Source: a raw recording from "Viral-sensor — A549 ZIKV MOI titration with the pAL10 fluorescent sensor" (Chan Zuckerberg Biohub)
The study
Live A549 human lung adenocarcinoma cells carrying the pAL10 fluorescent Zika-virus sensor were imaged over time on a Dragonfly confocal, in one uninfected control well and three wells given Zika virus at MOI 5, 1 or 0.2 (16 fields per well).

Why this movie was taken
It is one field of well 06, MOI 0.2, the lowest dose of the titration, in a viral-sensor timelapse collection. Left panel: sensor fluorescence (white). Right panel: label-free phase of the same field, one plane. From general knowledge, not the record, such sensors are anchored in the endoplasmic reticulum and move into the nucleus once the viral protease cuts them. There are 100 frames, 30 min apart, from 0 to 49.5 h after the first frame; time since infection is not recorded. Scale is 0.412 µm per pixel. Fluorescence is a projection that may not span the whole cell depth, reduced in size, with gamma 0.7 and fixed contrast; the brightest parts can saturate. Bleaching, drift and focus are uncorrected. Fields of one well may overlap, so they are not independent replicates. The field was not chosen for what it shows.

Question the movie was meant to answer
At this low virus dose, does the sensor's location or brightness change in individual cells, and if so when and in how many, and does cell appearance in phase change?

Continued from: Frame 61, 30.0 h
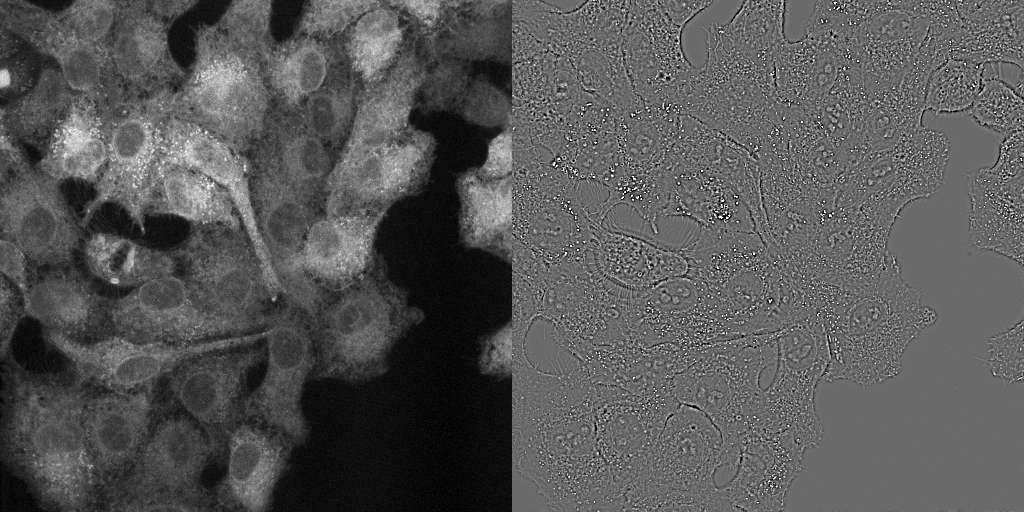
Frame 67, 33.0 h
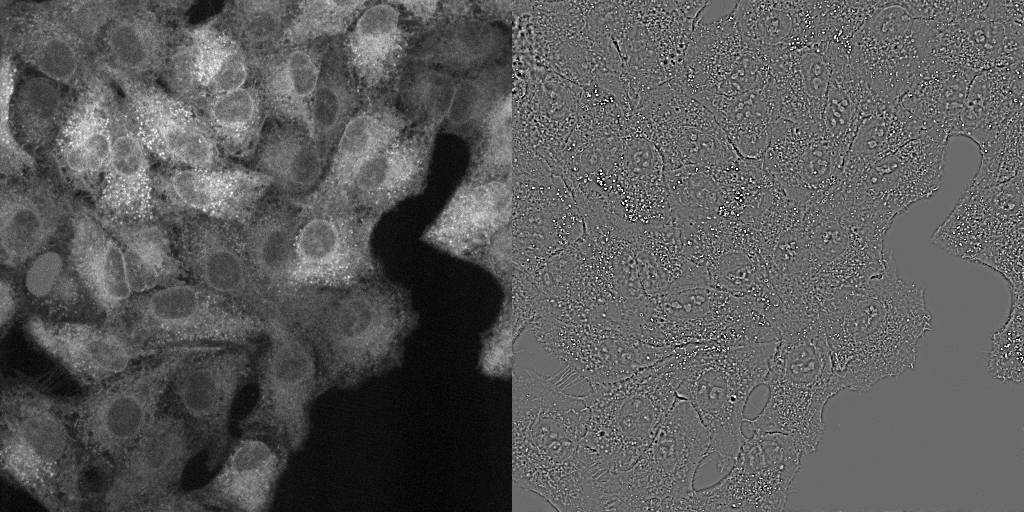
One protease-active cell is probably lost while another converts. In the upper-left cell the bright body, intact at 30.5 h, fades to a small diffuse patch at 31.0 h as a refractile, coarsely granular mass appears there in phase; the cell has probably died and lost its sensor.

A cell at the left of the island now moves its sensor from ER to nucleus. By 30.5-31.0 h the nucleus is a smooth disc, and by 33.0 h it clearly outshines the peripheral cytoplasm, roughly equals the last perinuclear sensor patch and has no envelope rim. Loss of cytoplasmic signal alongside nuclear gain fits cleavage from the ER anchor followed by nuclear import. Adjacent nuclei keep dark interiors and rims, so a focal shift cannot explain it. The cell stays spread, with no obvious phase change.

Elsewhere the population is still cycling. The retracted central cell has two daughters by 30.5 h. A bright upper cell rounds around dark chromosome-like gaps at 30.5 h and has divided by 31.0 h. Both pairs rebuild rimmed nuclei and respread, closing the central gap. Dotted cells do not convert, so dots alone do not mark protease activity.

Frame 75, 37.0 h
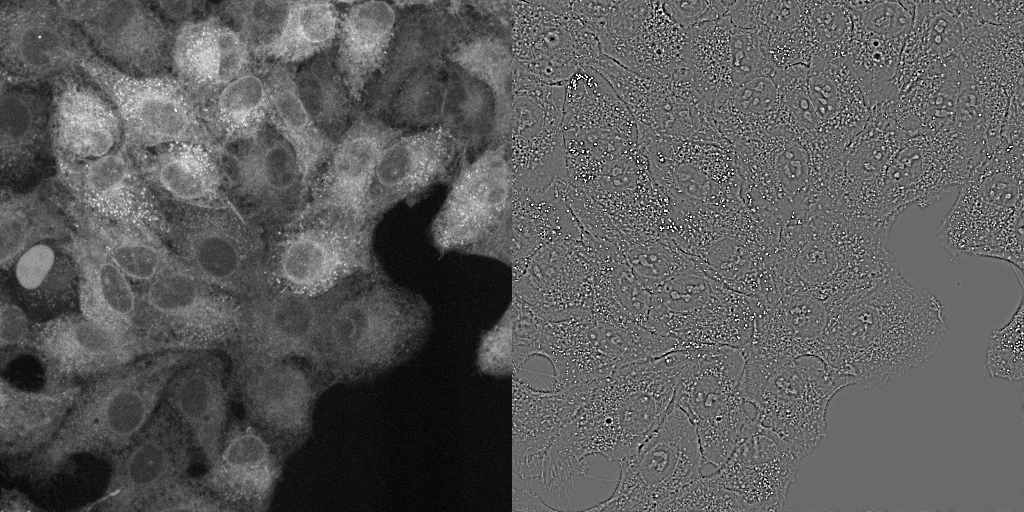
The left-side converted cell keeps moving sensor from its ER pool into its nucleus, strengthening the case for sustained Zika protease activity. The nucleus brightens steadily from 33.0 h, when it only matched the sensor patch beside it, to more than twice that patch by 37.0 h, when it is the brightest nucleus in the field. The patch fades, leaving dim cytoplasm with a few dots. Probably the protease is cleaving the remaining anchored sensor and newly made copies as they appear. The nucleus stays smooth and oval, so its envelope still retains the freed sensor, and the cell stays spread with no obvious phase change: hours of reporter conversion have not yet produced visible sickness in this cell.

Adjacent cells still show dark, rimmed nuclei, so no neighbour has visibly converted. The dotted cells stay unconverted too. The bright free-edge cell draws in around 34.5 h, then respreads with its rimmed nucleus intact, so this was transient contraction rather than division. At the upper border a bright cell is rounded around a sensor-free gap at 34.0 h, compact at 34.5 h and respreading from 35.0 h, probably a division seen only in part. Neighbours creep into the small lower gaps.

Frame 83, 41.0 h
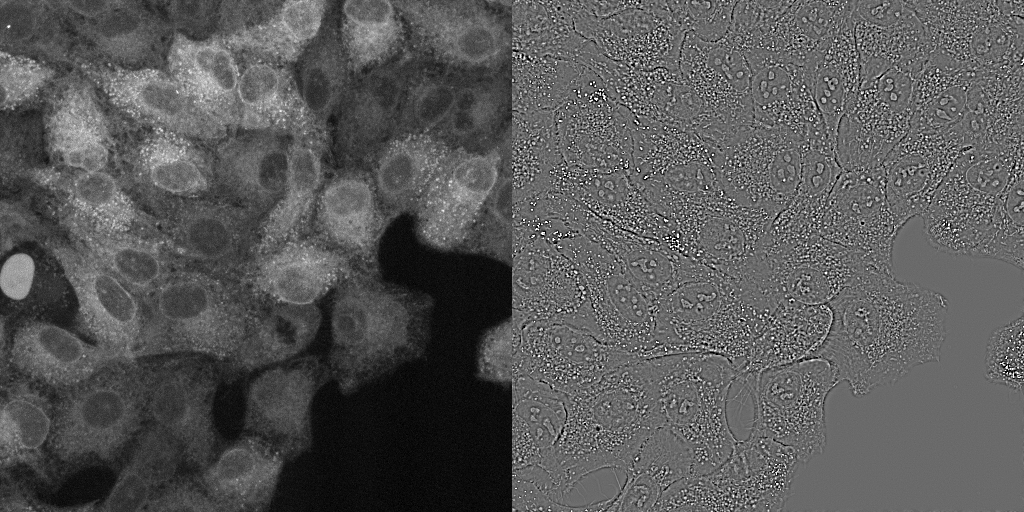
The converted left-side cell has almost emptied its ER pool of sensor into its nucleus, while its neighbours stay unconverted. Its nucleus is still smooth, oval and evenly filled, and even brighter by 41.0 h. Its cytoplasm has become darker than nearly all the surrounding cells, with only scattered dots. This is what continuing protease activity would produce, with freed sensor held in an intact nucleus. About ten hours after the first nuclear filling, the cell is still attached and its phase texture shows no clear damage. The adjacent cells keep rimmed nuclei, so any virus passed to them has not yet produced detectable protease.

Other cells keep migrating and probably dividing. A dim lower-central cell has an interphase-like nucleus through 40.5 h, but by 41.0 h it draws in behind a sharp phase border, its sensor surrounding an irregular dark gap. It is probably entering mitosis, and its retraction may have helped open the new slit nearby. The free-edge cell in the bay becomes more compact but keeps its nuclear rim, so its greyer nucleus is not convincing cleavage.

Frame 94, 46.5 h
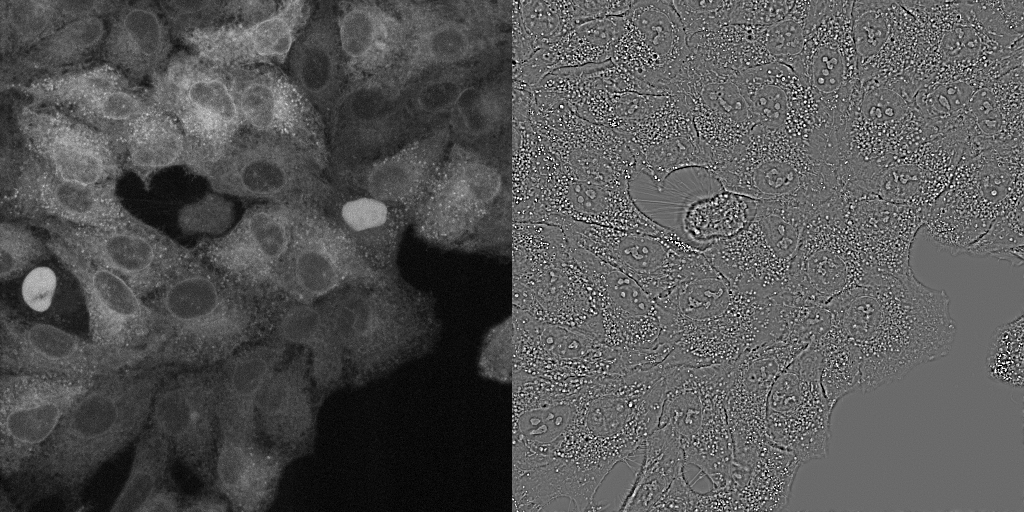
Another cell now shows Zika protease activity: the compact cell beside the bay moves its sensor from ER to nucleus. Its nucleus is still rimmed and dimmer than its cytoplasm at 41.0-41.5 h, loses its rim and nearly matches the cytoplasm at 42.0 h, equals it at 42.5 h, and by 45.5 h is almost three times brighter as the cytoplasm dims. This crossing comes about 9 h after the left-side cell's, several unconverted cells away. That could reflect a slower initial infection or virus released from a cell infected earlier; the movie cannot tell which.

The left-side nucleus stays bright, below the display limit, but gains a dark crease from 46.0 h, perhaps an envelope fold. Both cells remain spread, without obvious phase damage.

Uninfected-looking neighbours keep cycling. Upper-left cells round up at 43.0 h and respread with dotted, ER-like sensor, consistent with division. A dim central cell, spread at 45.5 h, has rounded onto retraction fibres by 46.5 h, probably entering mitosis, though injury remains possible.

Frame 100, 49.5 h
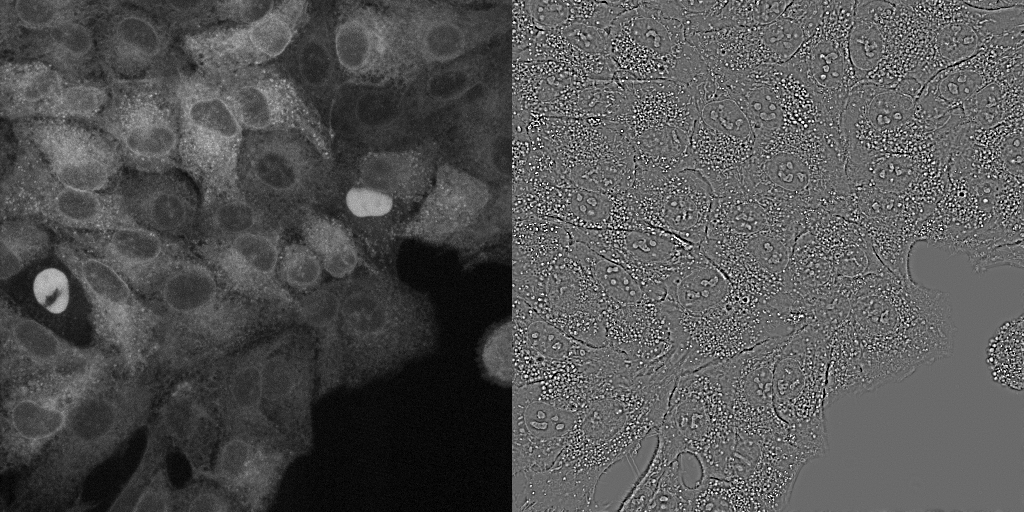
Two cells still hold freed sensor in intact nuclei above dim cytoplasm. Neither nucleus is saturated, so their high, nearly level brightness over the last hours suggests that import now only slowly adds to the pool. In the left-side cell, the crease is a dark cleft by 47.0 h. It is probably a fold or indentation admitting sensor-poor cytoplasm, since no sensor leaks out. Zika builds its replication compartment beside the nucleus (PMC13517270), and many converted nuclei in the MOI 5 well of this experiment are kidney-shaped or lobed, so a link with infection is plausible; unconverted nuclei here also fold, so the cause stays open. Both cells stay spread, without clear phase damage about 18 and 7 h after conversion.

Neighbours keep dividing. The rounded central cell gives two daughters by 47.0 h, ruling out injury; they spread and close the gap by 49.5 h. A cell near the bay rounds around a chromosome-like gap at 48.0 h, divides by 48.5 h and rebuilds rimmed nuclei. A right-border cell rounds up with coarse granules and a knobbly edge by 48.5-49.5 h; with no nucleus in view, dying and dividing cannot be separated.

At this dose few cells convert, and at widely spread times. Unconverted cells could still carry virus below detection.

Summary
The reporter behaves as an ER-anchored protein: uncut, it fills the cytoplasmic network and outlines dark nuclei. Zika protease made during infection should release it into the nucleus. Throughout the movie the island migrated, filled its gaps and divided, with a burst at 10.5-14.5 h and divisions from the first hours to 48.5 h. Daughters looked evenly bright while compact, then rebuilt rimmed, darker nuclei.

Four cells clearly fill their nuclei. Two at the left border start at about 15 h. Both then lose that pattern: the upper-left nucleus, notched by a vacuole-like body, disperses its sensor through the cell at 22.5 h before the cell rounds and turns granular, and the left-edge nucleus blebs, shrinks and abruptly dims at 24.0 h. A left-side cell starts at about 31 h, and a cell beside the bay at about 42 h; both drain their cytoplasmic sensor, stay spread and hold the nuclear signal to 49.5 h. An upper-left border cell with a small bright body in emptied cytoplasm (26-31 h) is a likely fifth, or what remains of the first; it fades as refractile debris appears. Neighbours keep rims and go on cycling.

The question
Largely answered for this field. The sensor relocates in four, perhaps five, cells: compare 14.5 h, when no nucleus is filled, with 20.0 h for the border cells, 37.0 h for the left-side cell and 46.5-49.5 h for the last two. In the left-side cell the nucleus rises from half to about four times the brightness of its cytoplasm between 30 and 39 h. One control field shows no lasting nuclear filling, whereas an MOI 5 field fills many nuclei by about 20 h, which supports dependence on infection.

Phase outcome differs. The two later cells show no rounding or damage 18 and 7 h after conversion; the border cells turn granular, and the upper-left one rounds, about 8-9 h after theirs. Unknown infection time, cells cut by the border, one control field and no viral stain prevent an infection rate.

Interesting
1. Phase texture becomes more granular between 30 and 49.5 h, in converted and unconverted cells. Strongly contrasted area within cells roughly doubles here, in another MOI 0.2 field and in the MOI 5 field, but rises little in one control field. Lipid droplets, lysosomes, debris, crowding or responses to nearby infection could contribute, and focus and density differ between fields, so the cause is uncertain. Lipid and lysosome dyes across many infected and control fields would test this.

2. Converted nuclei become indented. The left-side nucleus gains a cleft from 46.0 h without leaking sensor, and the upper-left one is notched by a vacuole-like body before its sensor escapes; kidney-shaped converted nuclei are common at MOI 5. Vacuoles, viral replication compartments or cytoskeleton may press on them, but unconverted nuclei also fold. Three-dimensional imaging of lamin, viral NS3 and cytoskeleton would help.

3. No converted cell is seen to divide, while neighbours do. Protease-active cells might arrest or die first, or quiescent cells might convert more readily; so few cells make this tentative. A cell-cycle reporter tracked with the sensor across many fields and the control could separate these.

